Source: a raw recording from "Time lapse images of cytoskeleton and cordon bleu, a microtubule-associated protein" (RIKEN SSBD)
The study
The authors ask how microtubules affect condensate formation and actin assembly by Cobl (cordon-bleu), an actin regulator at epithelial junctions. They combine recordings of cells with cell-free assays of purified proteins.

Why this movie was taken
It is one of three listed recordings of actin with Cobl, in a set that also includes actin alone and actin with Cobl plus taxol-stabilized microtubules. There are no cells. Rabbit skeletal muscle actin (1 µM, 20% Alexa Fluor 488-labelled) was mixed as monomers into polymerization buffer with 100 nM purified FLAG-tagged full-length mouse Cobl, without microtubules. Grey shows actin only; Cobl is not imaged. It is a single-panel TIRF movie, so only actin close to the glass is seen. The glass is coated with inactivated (NEM) myosin to tether filaments, in 0.5% methylcellulose at room temperature. There are 91 frames, 10 s apart, 0 to 15 min; the field is 82 µm wide (0.16 µm per pixel). The delay from mixing to the first frame is unknown. Images are lightly smoothed with one fixed contrast, without bleach or drift correction; brightness is not comparable between movies.

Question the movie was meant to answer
How does actin assembly proceed over time, in amount and arrangement, when Cobl is present without microtubules?

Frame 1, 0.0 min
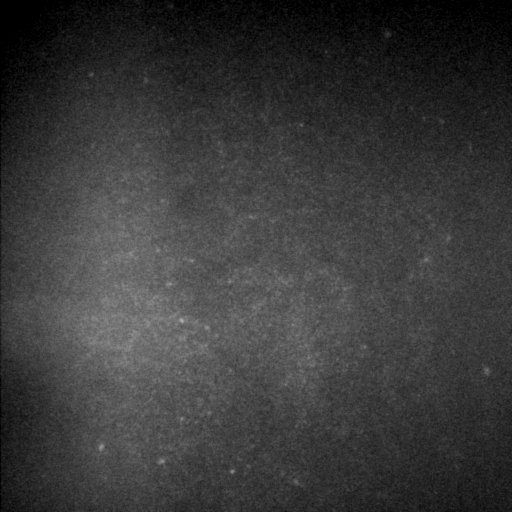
Actin here is caught near the start of assembly: most of it still seems to be monomer, with almost no resolvable filaments. Labelled actin gives a diffuse haze plus a few scattered spots, one or two slightly elongated. These spots could be short young filaments, oligomers, small aggregates or actin gathered on Cobl, and one frame cannot separate them. The haze probably comes from monomers in solution and stuck to the glass; its broad gradient follows uneven illumination, so it does not map actin density.

Purified actin monomers assemble slowly at first because dimers and trimers fall apart before they can grow. Once a stable nucleus forms, monomers add mainly at its fast-growing barbed end, in other work at roughly 10 subunits per second at 1 µM, or between 1 and 2 µm per minute. Cobl binds actin through three WH2 domains and is reported to help monomers form nuclei; some studies also describe severing or monomer sequestration. Inactivated myosin holds filaments to the glass, and methylcellulose crowds them toward it.

The experiment asks how many filaments Cobl yields without microtubules, how fast they lengthen, and whether they stay single or gather into bundles or foci. The sparse start suggests that nucleation had produced little surface-bound filament by now, although the unknown mixing delay prevents measuring a lag.

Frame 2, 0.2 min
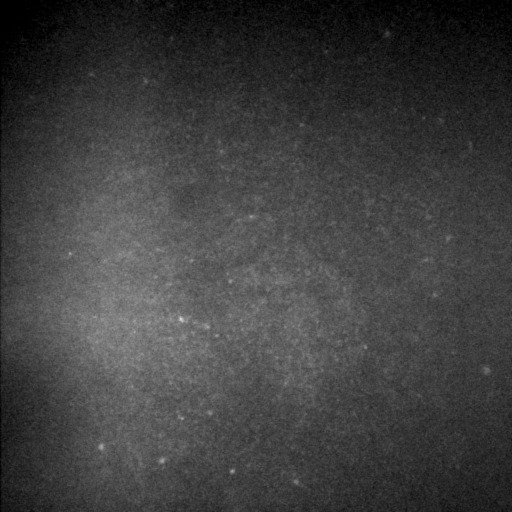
Actin has not visibly moved beyond its sparse start in these 10 seconds: no new resolvable filament has formed. The diffuse haze does brighten, by about a tenth and across most of the field. This could be labelled actin gathering at the glass or the focus settling, so it does not measure polymer. Nor does the lack of filaments mean polymerization is stalled. At the barbed-end rate expected for 1 µM actin, a filament would gain only about 0.2 to 0.3 µm in this time, roughly the blur of a single spot, so young filaments could be growing unseen.

Many of the brighter actin spots keep their positions, which suggests that they are held at the glass, probably by the inactivated myosin or by nonspecific sticking, instead of drifting through solution. Several faint spots appear, fade or brighten slightly, including one in a short row near the brightest haze. These changes are close to frame-to-frame flicker and could reflect brief binding or small shifts in height, so they are not evidence of Cobl-driven nucleation. Only spots that lengthen over later frames can be called filament seeds.

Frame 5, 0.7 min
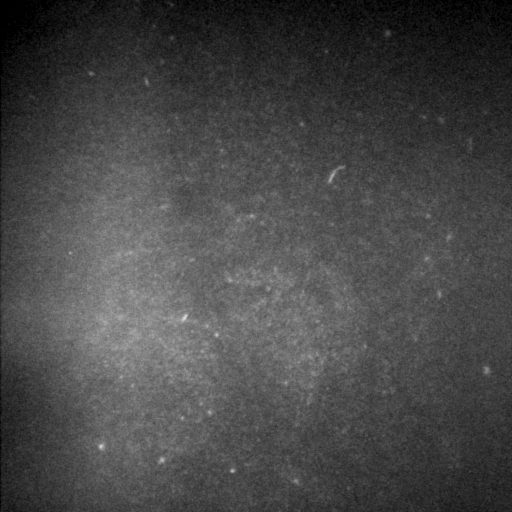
Actin filaments are now recognisable, and at least one was captured rather than built at the glass. A filament about 3.5 µm long appears between two frames 10 s apart, whereas barbed-end growth at 1 µM would add only about 0.2-0.3 µm in that time. It most likely assembled in solution and then settled into the TIRF layer, helped by methylcellulose and held by inactivated myosin. So polymer already existed out of view, and the sparse surface seen at the start understated assembly. The filament then bends while staying in place, as expected if only part of it is anchored, and any lengthening is slight.

The brightest of the earlier spots has become a rod of roughly 1.5 µm that swings to a new angle between frames, so it is probably a short filament pivoting on one tether. A few other spots look slightly elongated, consistent with early growth. Filaments remain few and separate, and without Cobl in view its contribution to nucleating them is unknown.

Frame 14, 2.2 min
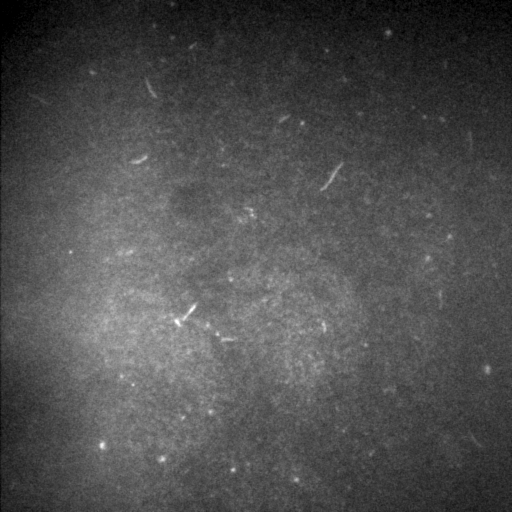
Actin has moved into measurable elongation at the glass. The pivoting rod has settled at one angle and grown from about 1.5 to 3.5 µm; one end stays put while the other advances, so the advancing end is probably barbed. The captured filament has lengthened from nearly 4 to 5.5 µm, and another slightly elongated spot now exceeds 3 µm. These gains, a little over 1 µm per minute, fit ordinary barbed-end growth at 1 µM actin, with no sign that Cobl caps ends or markedly slows elongation.

New filaments are also arriving. One starts as a spot near the rod and lengthens in place, as a surface-held seed would. A short, very bright piece beside the rod appears too abruptly for growth alone and shifts afterward, so it probably landed; its brightness may mean several filaments together. Most compact spots have not lengthened, so they are not productive seeds so far. Roughly a dozen filaments remain mostly separate, so productive nucleation seen at the surface is still sparse.

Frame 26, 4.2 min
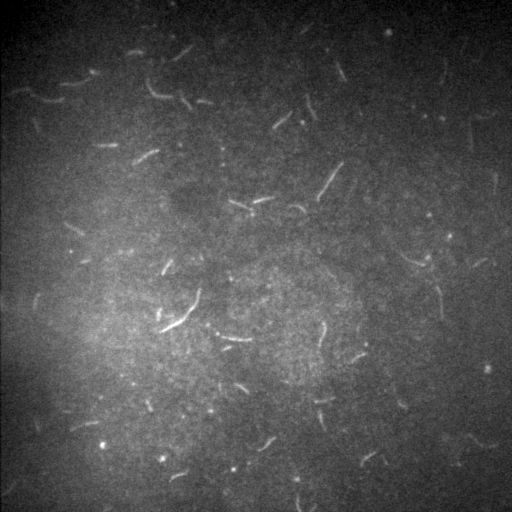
Actin assembly now adds filaments faster than it did earlier, while the filaments that can be followed for length mostly keep the same pace. Roughly a dozen filaments have become about 40 or more. Tracked ones gain about 1-1.5 µm per minute: the captured filament goes from 5.5 to about 7 µm, again from one end, and the one beside the rod from about 2 to 5 µm. Monomer is therefore probably not yet limiting, and the rising polymer comes from both number and length.

Some newcomers start short and lengthen, but one of about 5 µm appears within 20 s, too fast for growth, so it was probably captured. The count thus mixes nucleation with landing, and without an actin-alone comparison neither can be credited to Cobl.

The bright short piece swings round and lines up with the rod's end, making a continuous 9-10 µm filament, by annealing or by overlap. Most filaments stay separate, and most compact spots still grow nothing.

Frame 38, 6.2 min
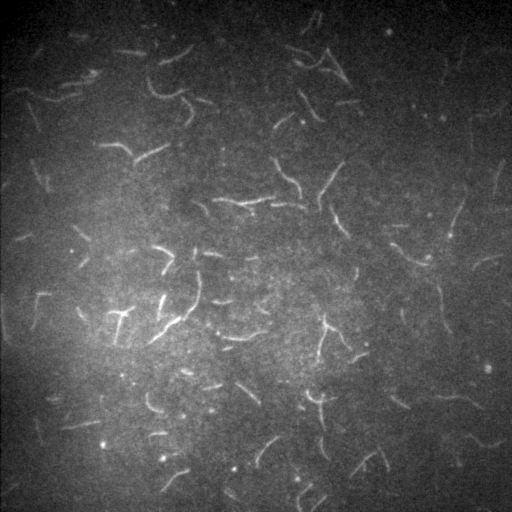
Actin filaments are still multiplying while tracked ends hold their pace, so the assembly that began sparsely is now becoming a loose field of touching and crossing filaments. The count rises from about 40 to roughly 65-75, and growing filaments gain about 1-1.3 µm per minute (the captured one reaches nearly 9 µm), so free monomer is probably not yet falling sharply. A minority do not grow: several short filaments stay at about 2-4 µm throughout these two minutes while their neighbours lengthen. Monomer loss cannot explain that. Their barbed ends are probably pinned or blocked, by the surface or by Cobl; barbed-end pauses also occur on inactivated myosin without Cobl (PMC4375888).

Much of the increase is still capture. Near the top edge, about three filaments settle within 20 s around one already growing there, and they meet at a compact spot. Another filament of several µm lands with its end on a different spot, so some spots hold polymer they did not visibly make. A roughly 5 µm arm appears just as abruptly against an existing filament, forming a Y. No Arp2/3 complex is listed in this mix, so it is probably a chance contact or Cobl-mediated attachment rather than branched nucleation.

The rod and bright piece now look offset where they meet, and both outer ends have extended by more than 2 µm. Pointed ends on inactivated myosin barely grow (PMC4375888), so this favours two overlapping filaments with outward-facing barbed ends over annealing. Thick bundles have not formed.

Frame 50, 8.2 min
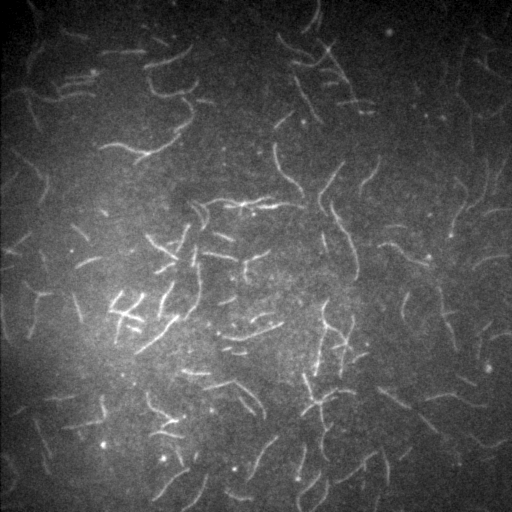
Actin is still gaining both number and length: roughly 100 filaments are now resolvable, and tracked ends still add about 1-1.3 µm per minute. Free monomer therefore probably remains well above the level that would stop barbed-end growth. Several newcomers of about 4-5 µm appear within 20 s, so capture from solution still contributes much of the rise.

Contacts are becoming common, but filaments mostly keep growing independently through them. The Y's short upper end extends beyond the junction by about 2 µm while its long stem also lengthens, which fits crossing filaments better than a branch. The rod and bright piece now show a small gap where they met, further evidence against annealing. Elsewhere, a long filament and a short fragment below it close a 5 µm gap, probably by growing toward each other.

Overlapping filaments brighten locally near the centre, perhaps a small bundle, but no thick cables form. Whether Cobl holds any contact is unresolved; crowding alone could align filaments. Most compact spots remain unproductive.

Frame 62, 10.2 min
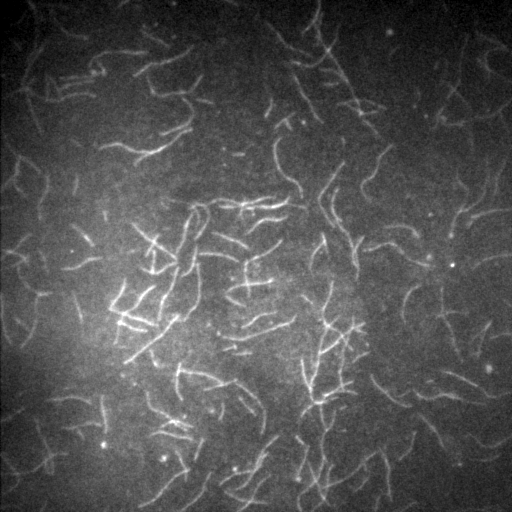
Actin filaments are still lengthening and arriving, and the field is turning from scattered filaments into locally connected clusters. Resolvable filaments now number perhaps 120-140, though crossings make counting less certain. A long central filament grows from about 10 to 12.5 µm at one end while its other end stays put, and the Y's upper tip gains about 3 µm. Rates of roughly 1-1.5 µm per minute show no sign of monomer running out.

Capture keeps supplying long newcomers: an arm of about 5 µm appears at a filament's end within 20 s, making an L, and a hooked filament with a 7 µm arm appears just as abruptly across a neighbour.

The Y's long stem grows into the crossing cluster below it, linking the two. Growth and landing alone could produce these contacts, so Cobl crosslinking is possible but not required. Overlaps brighten without becoming thick cables. A new bright compact spot persists for over a minute without sprouting a filament, so it is probably an aggregate.

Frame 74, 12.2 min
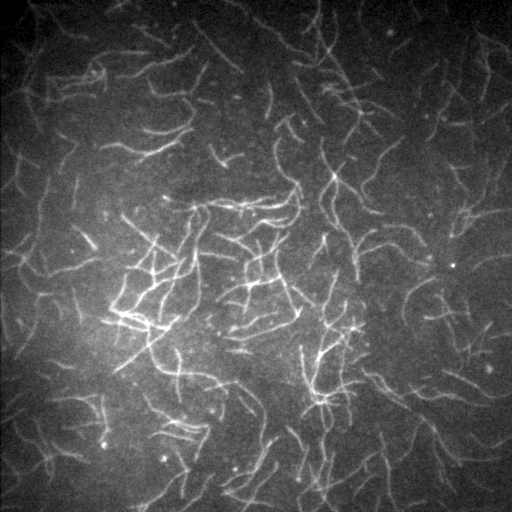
Actin polymer is now dense enough at the glass that individual growth and capture are joining clusters into a loose, patchy network. Capture still makes the largest jumps: an approximately 11 µm filament lands in the centre within 20 s, and a curved one soon links the end of the horizontal overlap to the filaments below. Another is laid down in steps, about 4 µm first and then roughly 14 µm within 20 s, across a neighbour as an X whose centre stays bright. Such lengths point to continued assembly in solution.

Elongation then tightens the connections. The central newcomer's lower end advances about 2 µm until it meets the tip of the long filament below, and free ends elsewhere add about 2.5 µm in two minutes. At roughly 1.2-1.4 µm per minute, growing ends still show no clear slowing, so monomer is probably not depleted. Two short filaments below the centre, one of which has barely grown since it appeared, instead come together into a single compact piece.

Crossings and paired filaments brighten. The brightest paired stretch checked carries a little under twice the signal of a nearby single filament, as two filaments would; thick cables and asters are absent. Random landing in a crowded layer explains most of this; Cobl crosslinking remains possible but untested here.

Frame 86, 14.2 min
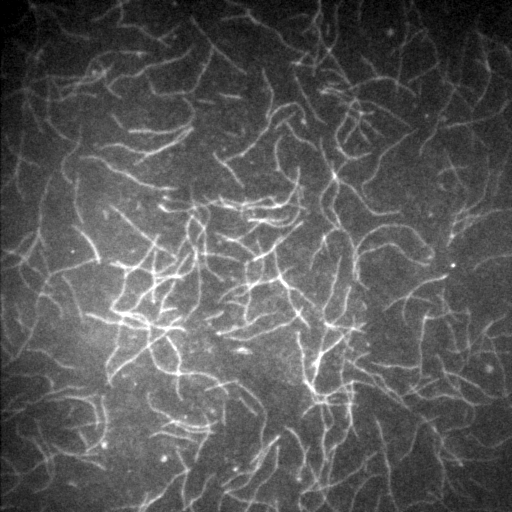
Actin is still elongating at its growing ends as it lands and connects, and another arrival shows capture in steps. Near the left end of the horizontal overlap, about 5 µm of a filament becomes visible first; within another 20 s the contour reaches roughly 15 µm. Subunit addition cannot do that, so a solution-grown filament is probably laying down along the glass. Another of more than 10 µm arrives by 13.8 min and touches the small V-shaped pair.

Growth remains ordinary. The V's lower arm, a right-hand tip below the crossing filaments, and a short bright filament at the left gain about 1-1.4 µm per minute, so depletion is still not evident. The bright filament reaches its neighbour's end. The central newcomer, which had met the filament below, now extends about 2.5 µm past it, so that contact was a crossing rather than annealing.

The network is denser, but these contacts neither block growth nor gather filaments into thick cables. Any Cobl crosslinking is therefore too weak to reorganise actin visibly here.

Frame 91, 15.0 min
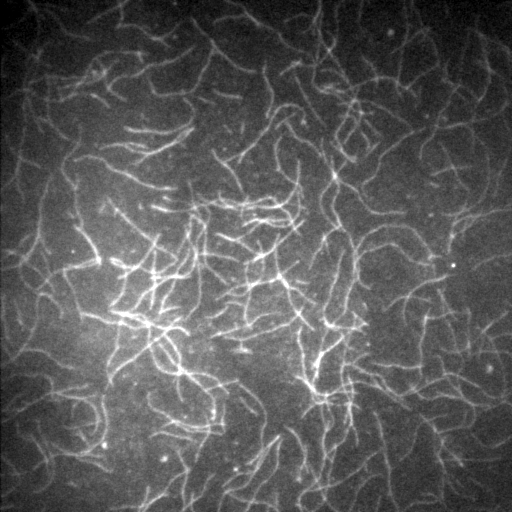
Actin ends the recording still assembling, and landing still adds length far faster than growth. From the crossing cluster at left of centre, about 9 µm of new filament appears beside existing ones by 14.8 min. Ten seconds later its visible contour reaches about 16 µm and curves down to the filaments below. Subunit addition would give only 0.2-0.3 µm, so a solution-grown filament is probably settling from one end to the other, although a second landing filament could contribute.

Free tips, including one beside that cluster, gain roughly 1 µm in 50 s, so monomer still seems well above the level that stops growth. The compact piece below centre puts out a side arm that reaches the long filament above it within about 20 s. That is too fast for a sprout adding subunits, so it is probably a small filament landing or one of the clustered pieces swinging up.

Over 15 minutes, actin went from scattered spots to a patchy network without thick cables or asters. Nucleation, much of it out of view, elongation and capture can explain this; Cobl's share requires the actin-alone recording.

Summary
Purified actin assembled by nucleation, elongation and capture at the glass. At 0.0 min labelled actin was mostly diffuse, with scattered spots. By 0.3 min a filament of about 3.5 µm had landed between frames, so polymer already existed out of view. Roughly a dozen filaments were present at 2.2 min, about 40 at 4.2 min, 65-75 at 6.2 min, 100 at 8.2 min and perhaps 120-140 at 10.2 min; later crossings prevented reliable counts.

Growing ends advanced by about 1-1.5 µm per minute throughout, often visibly from one end, presumably barbed. This lack of slowing suggests that monomer stayed well above the level that stops growth. A minority of filaments did not grow: some stayed at about 2-4 µm for minutes beside growing neighbours, so their ends were probably pinned or blocked. Meanwhile, inactivated myosin and methylcellulose probably held solution-grown filaments at the glass, including pieces of 10-16 µm after 10 min, some laid down in steps. Growth and landing joined clusters into a loose, patchy network by 12.2-15.0 min. Filaments grew through many contacts, and local overlaps brightened about as two filaments would, but neither thick cables nor asters formed.

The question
Largely answered for amount and arrangement at the glass. With Cobl and no microtubules, surface actin rises from almost no filaments (0.0 min) through sparse single filaments (2.2 min) and scattered contacts (6.2 min) to a patchy network (12.2 and 15.0 min), without a plateau. Both number and length increase, and arrangement changes mainly through crossing and overlap.

The movie cannot give the nucleation rate, because capture mixes with surface nucleation, the mixing delay is unknown, and polymer outside the TIRF layer is missed. Nor does it show what Cobl contributes, since Cobl is invisible. Two actin-alone recordings made the same way also show abrupt landing of long filaments and a patchy network, so neither requires Cobl; they even contain thicker bundles. They hold fewer filaments early, about 15 and 35 at 4.2 min against roughly 40-55 in three Cobl recordings. That fits more nucleation with Cobl, but with so few recordings and unknown delays it is only suggestive. Growing ends here move close to the rate reported for 1 µM actin on inactivated myosin alone, about 1.5 µm per minute (PMC4375888), so Cobl neither strongly speeds nor strongly slows them.

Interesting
1. Filaments of 10-16 µm land late. At about 1.2 µm per minute, a 15 µm filament needs roughly 12 min, so some probably nucleated near or before the first frame, or annealed in solution. Early nucleation is moderately likely; two filaments landing together could mimic it. Long arrivals also occur without Cobl. Pyrene-actin assays and two-colour annealing tests would help.

2. Many compact actin spots persist without producing filaments, and a few hold filaments that land on them. They could be aggregates or Cobl-actin condensates. Such persistent spots are common here and in one other Cobl recording but rare in a third and in both actin-alone recordings, so Cobl alone does not predict them. Confidence is low. Label Cobl, and measure their recovery after bleaching.

3. Some filaments stall while neighbours grow, and some bright crossings persist, including one above and right of centre from 11.0 to 15.0 min. Cobl could block ends or hold junctions weakly, but surface tethers or chance overlap would look similar; one actin-alone recording also has many non-growing filaments and the other few. Confidence in a Cobl role is low. Compare pauses and junction lifetimes with and without labelled Cobl at varied myosin density.

